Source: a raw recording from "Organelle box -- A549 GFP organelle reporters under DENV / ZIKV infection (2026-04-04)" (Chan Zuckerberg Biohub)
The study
Live A549 human lung adenocarcinoma cells, each well carrying one GFP-tagged organelle marker (seven markers in all), were filmed uninfected, with Dengue virus or with Zika virus, generally one well per condition. The collection allows organelles and cell state to be compared across conditions over time.

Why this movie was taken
It is one of nine fields of the uninfected control well (D1) for the EDC4 marker; it was not chosen for what it shows and may be uneventful. Left panel: GFP-tagged EDC4, a marker for P-bodies, as a maximum projection that may not span the cells' whole depth, shown with gamma 0.7 and fixed contrast; the brightest parts can saturate. Right panel: label-free phase of the same field, one plane, reconstructed from brightfield. Spinning-disk confocal, 0.352 µm per pixel. Only 5 frames, at 0, 6, 12, 18 and 24 h after the first, so cells can move, divide or detach unseen between frames. No virus was added to this well. No correction for bleaching, drift or focus. Fields of one well may overlap and are not independent replicates.

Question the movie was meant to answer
Without virus, how do the EDC4 signal, its distribution within cells, and the number and shape of the cells compare from frame to frame over 24 h?

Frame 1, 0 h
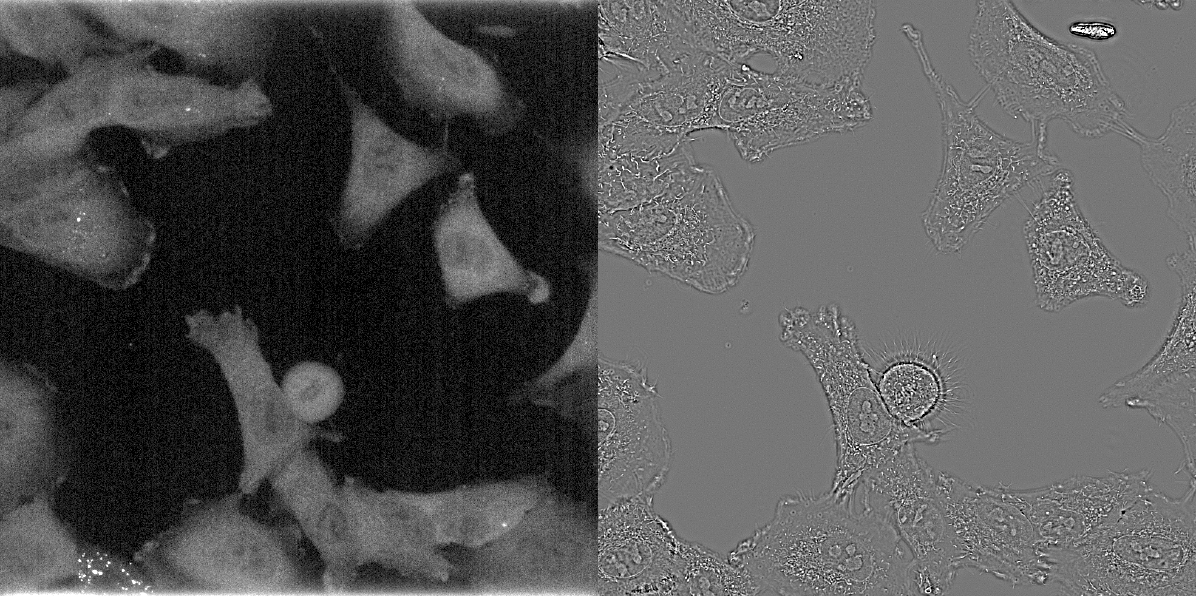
These A549 lung adenocarcinoma cells are in a sparse, growing culture, and each carries GFP-tagged EDC4. EDC4 is a scaffold that, from other work, binds the decapping enzyme DCP2 and its regulators and recruits XRN1, helping couple cap removal to RNA decay (PMC13103063). Most P-body proteins exchange between a soluble cytoplasmic pool and P-bodies, condensates of untranslated mRNA and decay factors, and the bodies come and go with translation, stress and the cell cycle. With no virus added, this well shows how far that balance and the cell population drift on their own over 24 h.

At the start, most of the EDC4 signal is diffuse in the cytoplasm and somewhat weaker over nuclei. Most cells show few or no distinct puncta, though small or dim P-bodies could be lost in the noise. One cell at the lower edge holds a dense cluster of bright puncta, probably P-bodies, and a broad cell at upper left has about six sparser, mostly dimmer foci, so cells already differ widely.

The spread cells adhere well, and several are elongated, with ruffled edges or thin tails that suggest migration into open space. One cell has rounded up, ringed by retraction fibres, and EDC4 is reduced in a central bar, probably the chromosome plate of a metaphase cell. It shows no foci, as expected if P-bodies disperse in mitosis, as seen in other human cells (PMC3534667). The culture therefore appears to be proliferating.

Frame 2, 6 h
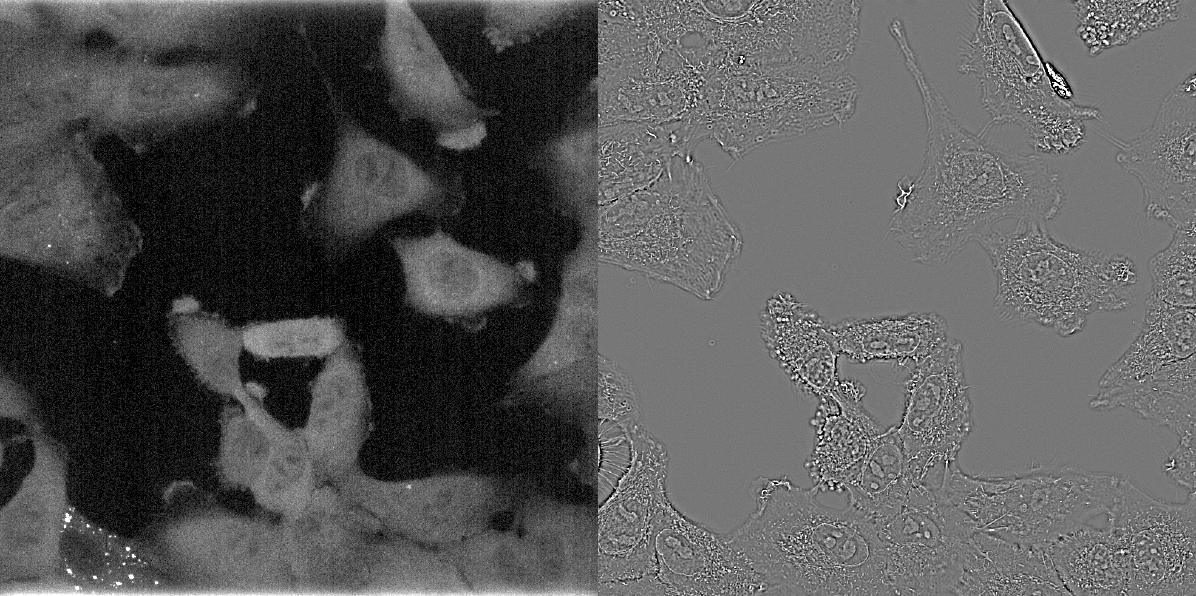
The culture kept dividing and rearranging while EDC4 stayed largely diffuse. The rounded cell is gone, and where it and its elongated neighbour stood there is now a cluster of about five small, adherent cells around a cell-free gap. This fits the mitotic cell completing division and its daughters respreading, as the metaphase reading predicted. The extra cells suggest a second division or arrivals from nearby, but six hours is too long to assign lineages. At the left edge, retraction fibres now radiate from a cell almost entirely out of view, so another cell is probably rounding up there.

The narrow cell bridging the gap has the brightest diffuse EDC4 of the group. It covers only about 300 µm², against nearly 1,000 µm² for the well-spread cells, so it is probably thicker and need not hold more protein. Elsewhere, the tailed cell has broadened by about a tenth, and its neighbour has pulled in its pointed outline without losing area, consistent with active protrusion and retraction.

The puncta-rich cell at the lower edge still has many bright foci, now scattered around a dark nucleus. Its nuclear signal is only about half that of its neighbours, so this cell differs in its diffuse pool as well as in its foci. The upper-left cell keeps its few weaker foci from 0 h. Most other cells still show few or none, so the difference between cells persists.

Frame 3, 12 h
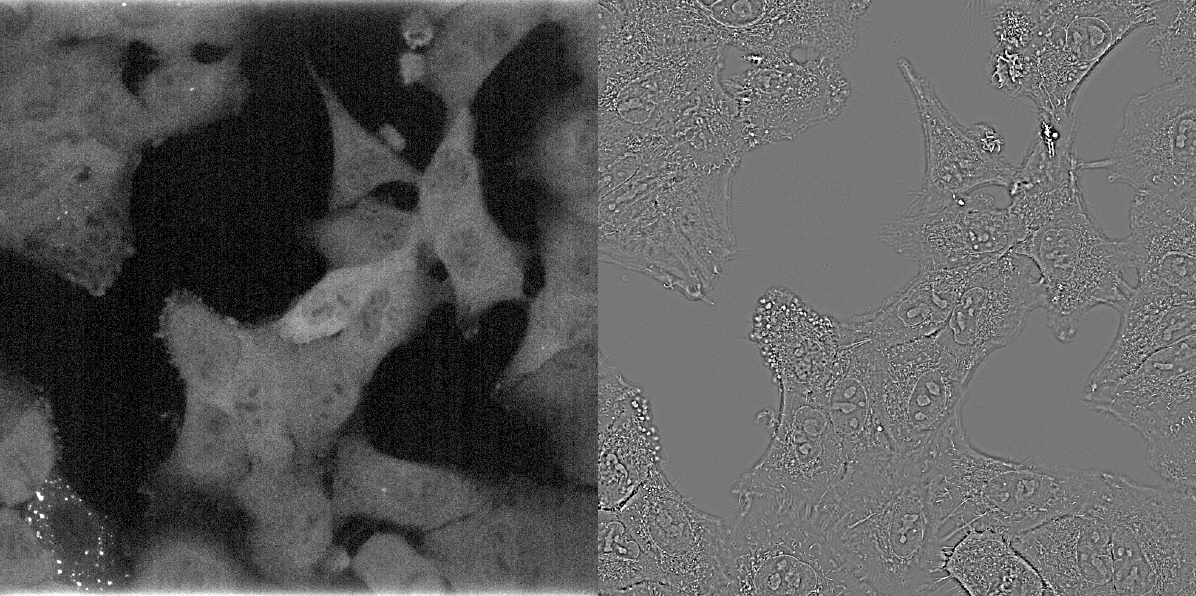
The cells have spread and joined into a more continuous sheet, while the EDC4 balance barely moved. The small cells around the gap have flattened and closed it, and their cluster now touches the cells above, forming a bridge across the open space. This is probably lamellipodial spreading after division plus migration, with cell-cell contacts holding neighbours together. At the lower edge a compact cell with retraction fibres has even EDC4 and no visible nucleus, so it is probably rounding up for mitosis.

The narrow bright cell is no longer recognisable. A broader cell near its place may be the same one after flattening, though the match is uncertain. Its cytoplasm is as bright as the narrow cell's was, which thickness alone would not predict, so it may hold more reporter. Where the broad tailed cell stood, there is now a smaller tailed cell with another just below, either from division or from a neighbour moving in.

EDC4 remains mainly diffuse, with darker spots inside several nuclei that match nucleoli in phase, so it is largely excluded from them. The puncta-rich cell keeps its bright foci and dim nucleus at 12 h, so this is a lasting state of that cell and not a brief fluctuation; its neighbours have not acquired it.

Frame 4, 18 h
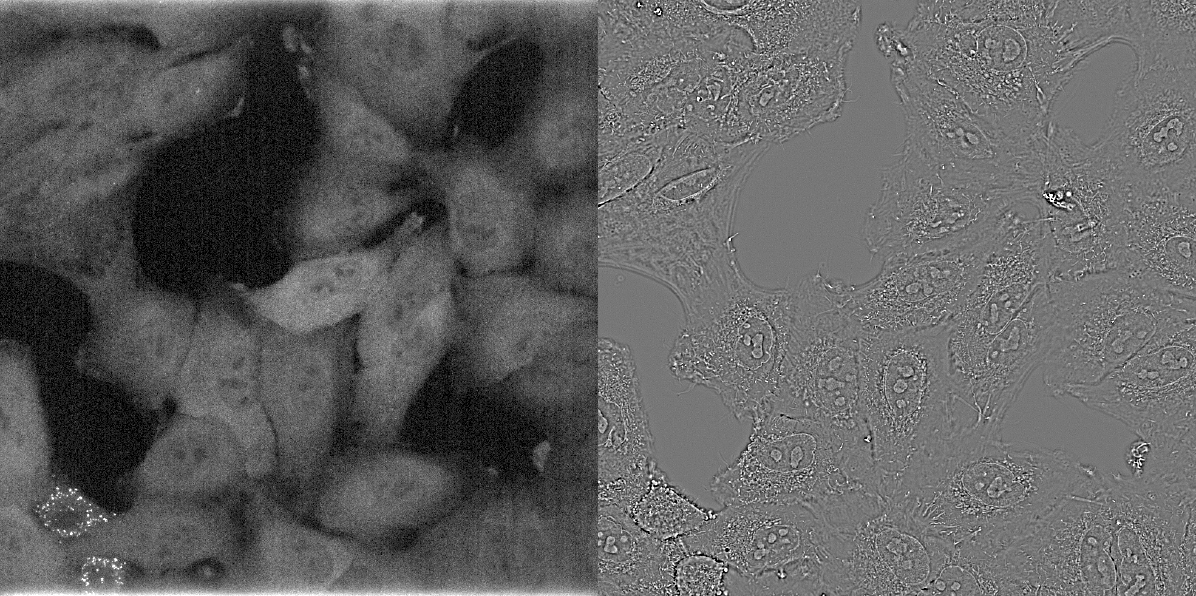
The sheet kept closing its open spaces, and the puncta-rich state now occupies two cells. Cells from the upper-left group have joined the central cluster, splitting the large gap in two, and the spaces on the right have narrowed. Growth and spreading probably both contribute. Smooth, concave edges spanning the gaps suggest tension carried by actin at cell borders.

At the lower edge, two small, compact cells each hold a ring of bright EDC4 foci around a darker, probably nuclear, centre, where one such cell was evident at 12 h. Division is a good explanation. In other human cells P-bodies disperse in mitosis, re-form afterwards, and their number is not inherited (PMC3534667), so daughters this rich would have rebuilt their foci because they share the mother's reporter or P-body chemistry. Entry of a second cell from outside the field is possible, and compactness could also mean stress.

Elsewhere EDC4 remains mainly diffuse, and the weaker foci of the upper-left cells have become hard to find, through real loss, spreading, bleaching or local focus. The bright central cell still exceeds most of its neighbours although it now lies within the sheet, covering about 630 µm², roughly twice the narrow cell's area at 6 h, at similar brightness. If it is the same cell, higher expression becomes more plausible than thickness alone.

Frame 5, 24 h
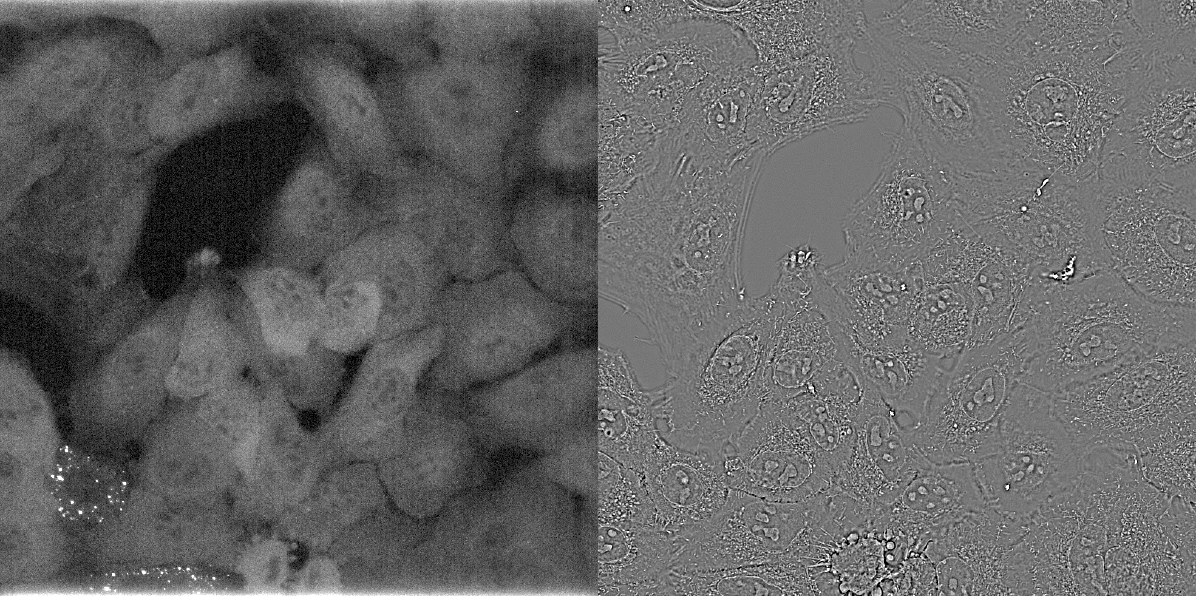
The culture is now nearly confluent. Cells have filled the lower-right gap and narrowed the others, probably by division, spreading and migration together. Where the bright central cell lay, two compact, adjoining cells share similarly high diffuse EDC4. They are probably its daughters, although the division went unseen: together they cover about the same 630 µm² as the one bright cell did. The shared brightness favours inherited high expression, but their compactness still leaves thickness as a contributor.

Both puncta-rich cells persist and have spread out, one scattering its foci across a broader area and the other lying along the lower edge, partly out of view. This fits daughters respreading after division and weakens my stress explanation for their compactness. The better-seen cell still has a nucleus clearly dimmer than its neighbours'. Neighbours remain mostly diffuse despite crowding, so P-body enrichment seems to belong to these cells, perhaps as a lineage.

Near the lower edge, two bright, bleb-edged lobes lie side by side, each crossed by a bar where EDC4 drops by roughly a third. The bars are roughly parallel and about 15 µm apart, as separated chromosome sets would be, so this is probably a late, blebbing division. A dying cell is less likely but one frame cannot exclude it.

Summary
EDC4 scaffolds mRNA decapping and, from other work, is a core part of P-bodies. In these uninfected A549 cells, its distribution differed far more between cells than over time. At every time point most cells showed diffuse signal and few or no puncta, while one cell at the lower edge held many bright foci at 0, 6 and 12 h. Two such cells were present at 18 and 24 h, probably daughters of the first. A broad cell at upper left carried a few weaker foci early on that had become hard to find by 18 h.

Meanwhile the sparse culture became nearly confluent. A rounded, probably metaphase cell at 0 h was replaced by 6 h by a cluster of small adherent cells. The cluster closed its gap and bridged to its neighbours by 12 h, merged with the upper-left group by 18 h, and left only small openings by 24 h. Division, spreading and migration probably all contributed. A bright diffuse cell seen at 12 and 18 h was replaced by a bright pair of the same total area at 24 h, when a blebbed, two-lobed structure, probably a late division, also appeared.

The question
The movie answers this partly. Across all five frames the EDC4 pattern stayed mostly diffuse, with the rich foci confined to one cell, later two. Sparse foci in other cells fell from about 17 detected at 0 h to 2-4 at 18 and 24 h; this may be real, but bleaching, spreading or focus could hide dim foci. Cell cover rose from about half the field to at least nine tenths, visible nuclei from roughly 20 to roughly 35 by eye, and elongated, tailed cells gave way to broader or polygonal cells in contact. Diffuse brightness within cells changed little, falling about a tenth, which cannot be assigned to EDC4 because thickness, bleaching and focus also affect it. Six-hour gaps hide divisions and arrivals, so growth rate and lineage remain uncertain. One field cannot represent the well.

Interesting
1. The puncta-rich state lasted 24 h, with nuclear signal about half that of most neighbouring cells. Another field of this well holds a similar cell, rich in foci and equally dim in the nucleus for all 24 h, so this is a recurring minority type. These cells may express intact reporter that condenses well, or have shifted EDC4 into P-bodies. P-body number is not inherited in other human cells (PMC3534667), so a lineage would more likely pass on the reporter or a stable regulatory state. Persistence is well supported, inheritance moderately. Test with frequent imaging, sorting, regrowth and DCP1A or DDX6 staining.

2. In most cells the nuclear signal is only modestly below the cytoplasmic signal, apart from nucleoli. GFP-EDC4 is too large to diffuse freely through nuclear pores, and EDC4 forced into nuclei forms dots, not an even haze (PMC9987799). A GFP fragment is therefore a serious candidate, alongside nuclear EDC4 or cytoplasm projected over the nucleus. Autofluorescence alone is unlikely, because puncta-rich cells lack half of the signal. This questions my earlier reading of all diffuse signal as soluble EDC4. I am confident of the pattern, not its cause. Test with untagged cells, a GFP blot, EDC4 knockdown and single optical sections.

3. The bright cell at 18 h and the bright pair at 24 h have diffuse signal without obvious foci, so high signal alone may not build P-bodies. Confidence is moderate, because thickness contributes and the signal may not be intact EDC4. Test with a volume marker and EDC4 titration.

